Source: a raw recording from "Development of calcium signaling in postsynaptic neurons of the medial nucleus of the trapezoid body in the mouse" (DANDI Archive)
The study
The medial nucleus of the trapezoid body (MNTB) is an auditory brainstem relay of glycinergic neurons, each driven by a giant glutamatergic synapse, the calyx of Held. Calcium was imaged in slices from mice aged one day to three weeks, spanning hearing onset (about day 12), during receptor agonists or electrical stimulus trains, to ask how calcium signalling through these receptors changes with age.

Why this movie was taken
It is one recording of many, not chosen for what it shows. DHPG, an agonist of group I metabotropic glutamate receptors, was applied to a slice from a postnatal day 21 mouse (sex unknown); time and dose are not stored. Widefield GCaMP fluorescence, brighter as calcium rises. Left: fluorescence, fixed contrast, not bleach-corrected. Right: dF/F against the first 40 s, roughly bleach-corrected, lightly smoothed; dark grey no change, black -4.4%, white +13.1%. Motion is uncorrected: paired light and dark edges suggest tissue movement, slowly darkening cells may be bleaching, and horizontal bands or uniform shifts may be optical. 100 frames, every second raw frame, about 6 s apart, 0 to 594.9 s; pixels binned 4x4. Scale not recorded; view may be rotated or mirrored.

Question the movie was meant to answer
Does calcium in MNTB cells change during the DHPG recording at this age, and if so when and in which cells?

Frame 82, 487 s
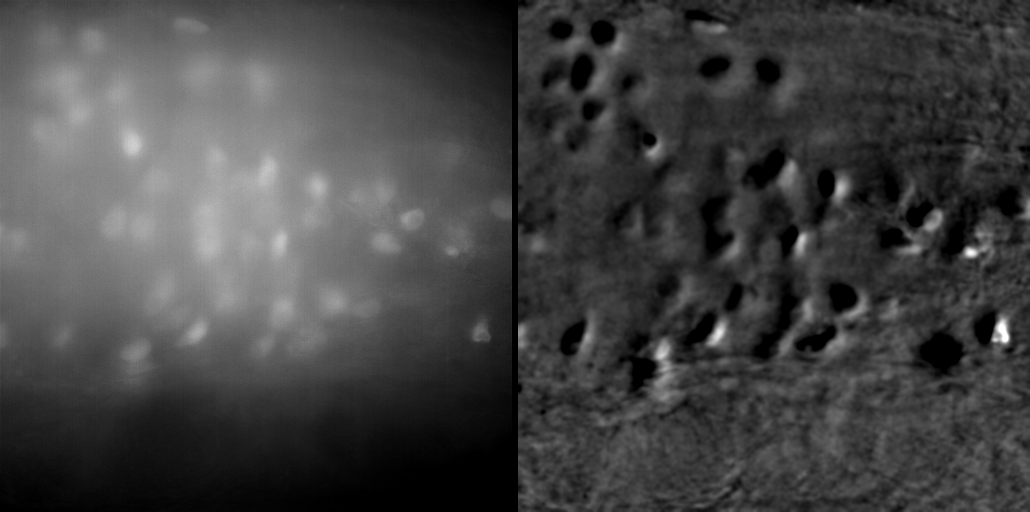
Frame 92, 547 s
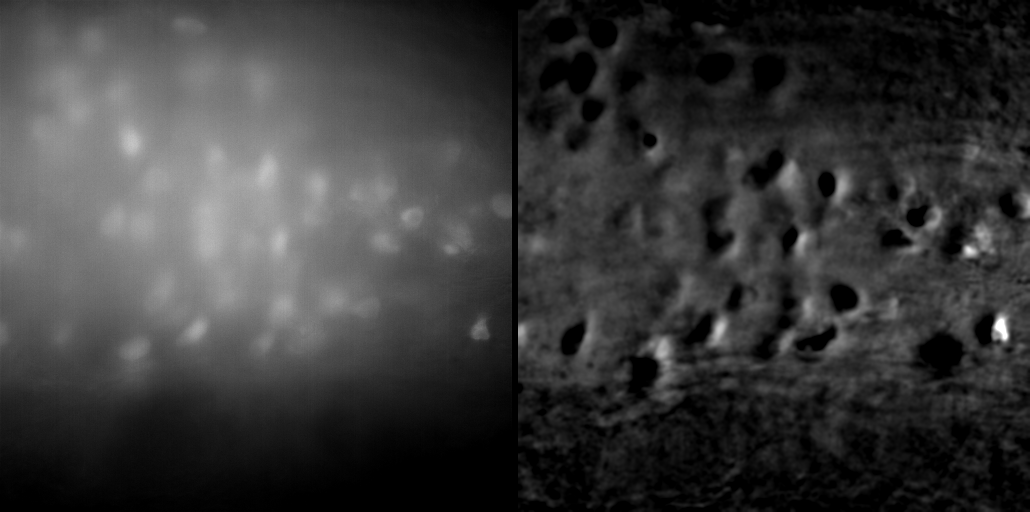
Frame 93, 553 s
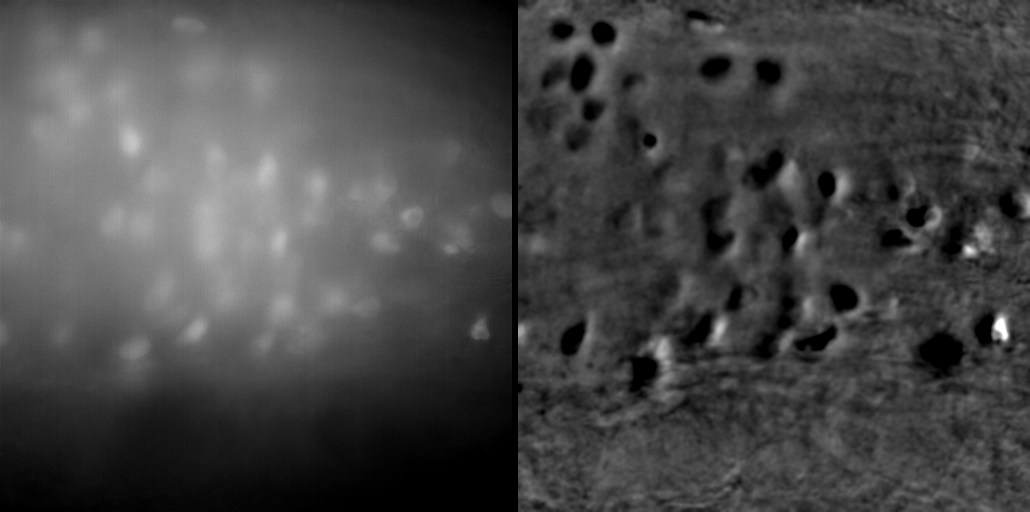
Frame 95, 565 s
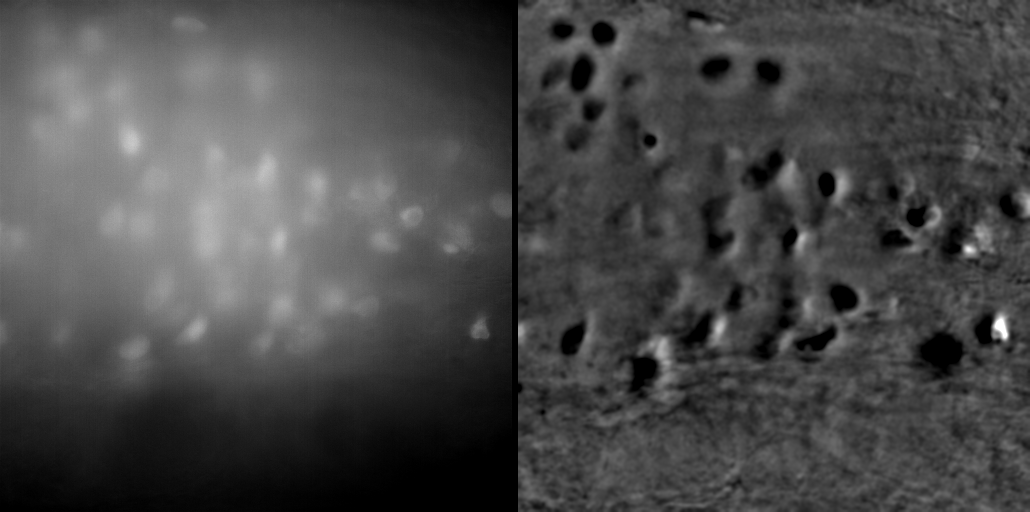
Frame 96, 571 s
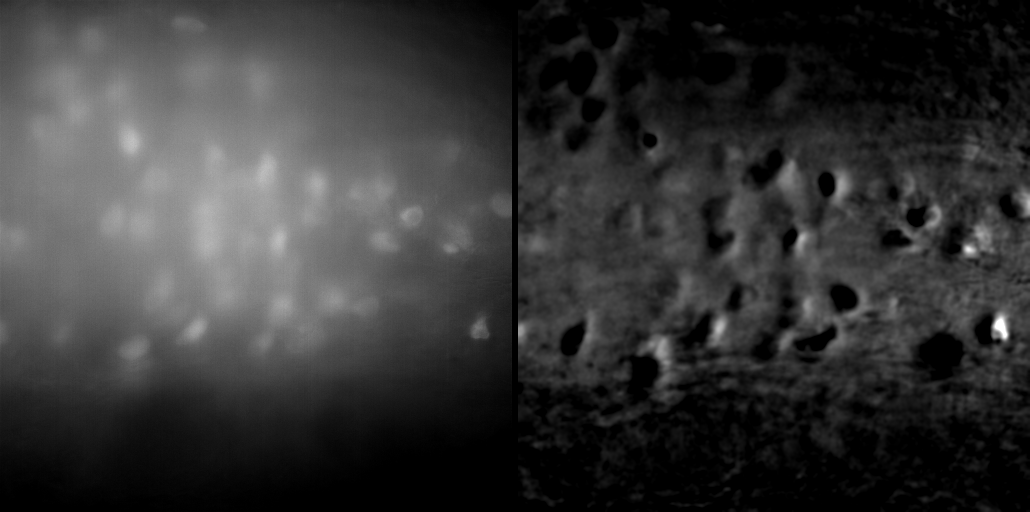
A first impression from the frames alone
One neuron loses almost all its GCaMP signal within about 18 s, apparently across its whole outline. Seen: the soma is steady to 439 s, has a deep loss by 457 s and does not return by 595 s, while the wedge cell next to it persists. The final dark dF/F body is filled and irregular with short projections, unlike the paired crescents that drift gives other cells. That outline suggests the proximal processes emptied too. Inference: membrane rupture with loss of soluble indicator is likelier than calcium clearance, because the loss is near complete, lasting and confined to one cell. No brightening precedes it at 6 s sampling. A link to DHPG is unsupported.

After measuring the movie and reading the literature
One neuron loses nearly all its indicator signal
During a ten-minute recording from a mouse brainstem slice, one of about 51 detected nerve cells lost nearly all of its calcium-sensor glow within about half a minute and did not recover, most likely because its outer membrane failed, although no test of membrane failure was possible.

The tests that would prove membrane rupture could not be run: the file has no red image, no viability dye and no skipped frames. What follows separates the seen from the inferred.

Seen: one of 51 detected somata in this postnatal day 21 MNTB slice goes dark. Apart from slow fading and drift it holds until 439 s, keeps 42% of its contrast at 451 s, 21% at 457 s and 5% at 475 s, and then stays at background. The tail fits an exponential with a time constant near 12 s. Field position and sharpness do not change meanwhile, and the neighbouring wedge-shaped cell persists. Drift, focus and display scaling therefore do not explain the loss. The lost area is a smooth disc, so the first reader's claim that processes emptied is not supported.

Could processing have made it? Binning, 8-bit conversion and taking every second frame cannot remove one cell over six frames while sparing its neighbour. They can hide a calcium flash shorter than 6 s. They could also produce or distort the faint glow seen beside the cell. That glow peaks at 0.6%, about one grey level. It exceeds all 236 comparison positions at two frames but not at the two flanking ones, its place was chosen after looking, and the same patch rises again to 0.4% at frame 92. I count it as weak support only.

Inferred: membrane failure with escape of soluble GCaMP6f, about 75% likely. The loss is abrupt, near-total and lasting, and acute slices contain injured, calcium-loaded neurons. Against it, no brightening precedes the loss, as calcium entry into a resting cell should cause. The cell may have been calcium-saturated already; a return of such a cell to low calcium is then the main rival.

No repeat was accepted among 372 somata in five other movies. That negative is incomplete: only 7 of 17 flagged drops were viewed, and one soma in 16244222 disappears early in a way I did not resolve. DHPG cannot be assessed, because its timing is not stored, there is one cell, and there is no vehicle movie.

The source paper averages 8-12 cells per slice and, in the text read and searched, does not mention cell loss. The nearest opened work counts dying neurons in acute slices (PMC11232372). What remains new is the time course of one loss in one cell: probably an ordinary cell death, useful as a caution when cells are averaged automatically.

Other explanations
1) Calcium clearance from a long-saturated cell, GCaMP returning to its dim state: about 13%. For: needs no lysis, explains the absent rise; GCaMP's large range could look near-total. Against: other somata stay visible; the end level is at or slightly below background.
2) Cell moved, detached or left focus: about 5%. Against: shift and sharpness unchanged; loss fades in place. For: the slice drifts elsewhere in the movie and fell by about 1 px just after.
3) Quenching or breakdown of indicator in an intact cell: about 5%. Against: abrupt, one cell only, unchanged light.
4) Camera, splice or display artefact as cause of the loss: about 1-2%. Against: neighbours unaffected, smooth over six frames.
For the glow alone, not excluded: 8-bit rounding, video compression beside a changing object, residual background structure, or a neighbour's calcium response.
DHPG as cause: not testable; application time is not stored, n = 1 cell, no vehicle movie.

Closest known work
Nearest opened: PMC11232372 (passages), neonatal acute mouse slices with GCaMP6s and propidium iodide. Same: injured, calcium-loaded and dying neurons in acute slices. Differs: neocortex at P8-12; in the passages read, counts of such cells, not the moment one loses its indicator. What is left as new: the time course of one such loss in one P21 MNTB neuron.
PMC9449453 (passages): disappearance of labelled neurons as a sign of neurotoxicity; differs in culture and glutamate exposure.
PMC6294780 (passages): single-cell timing of membrane rupture in pyroptotic macrophages; there ion flux and swelling come first, and no preceding calcium rise is seen here.
PMC7643106 (passages): slice neurons losing membrane potential in ischaemia; no indicator loss in the passages read.
Abstracts only, not opened: PMC10987646, PMC8167089, PMC10611922, membrane rupture and protein release in other cells.

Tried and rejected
Drift, defocus and display clipping as the cause of the loss: rejected. Dark outline as proof that processes emptied: rejected. Symmetric halo: too weak to use. Candidate repeats: 7 of 17 flagged viewed, none accepted, 10 not viewed. A second scan that follows each soma also gave drops of 0.50-0.62 in dim or drifting objects of 16244222, 16244199 and 16244306, not individually examined except near x260 y288 and x232 y158 of 16244222; the main event scores 0.92. First scan printed nothing. Core tau 11.6 +/- 0.7 s against rim 13.0 +/- 0.9 s: no usable difference.

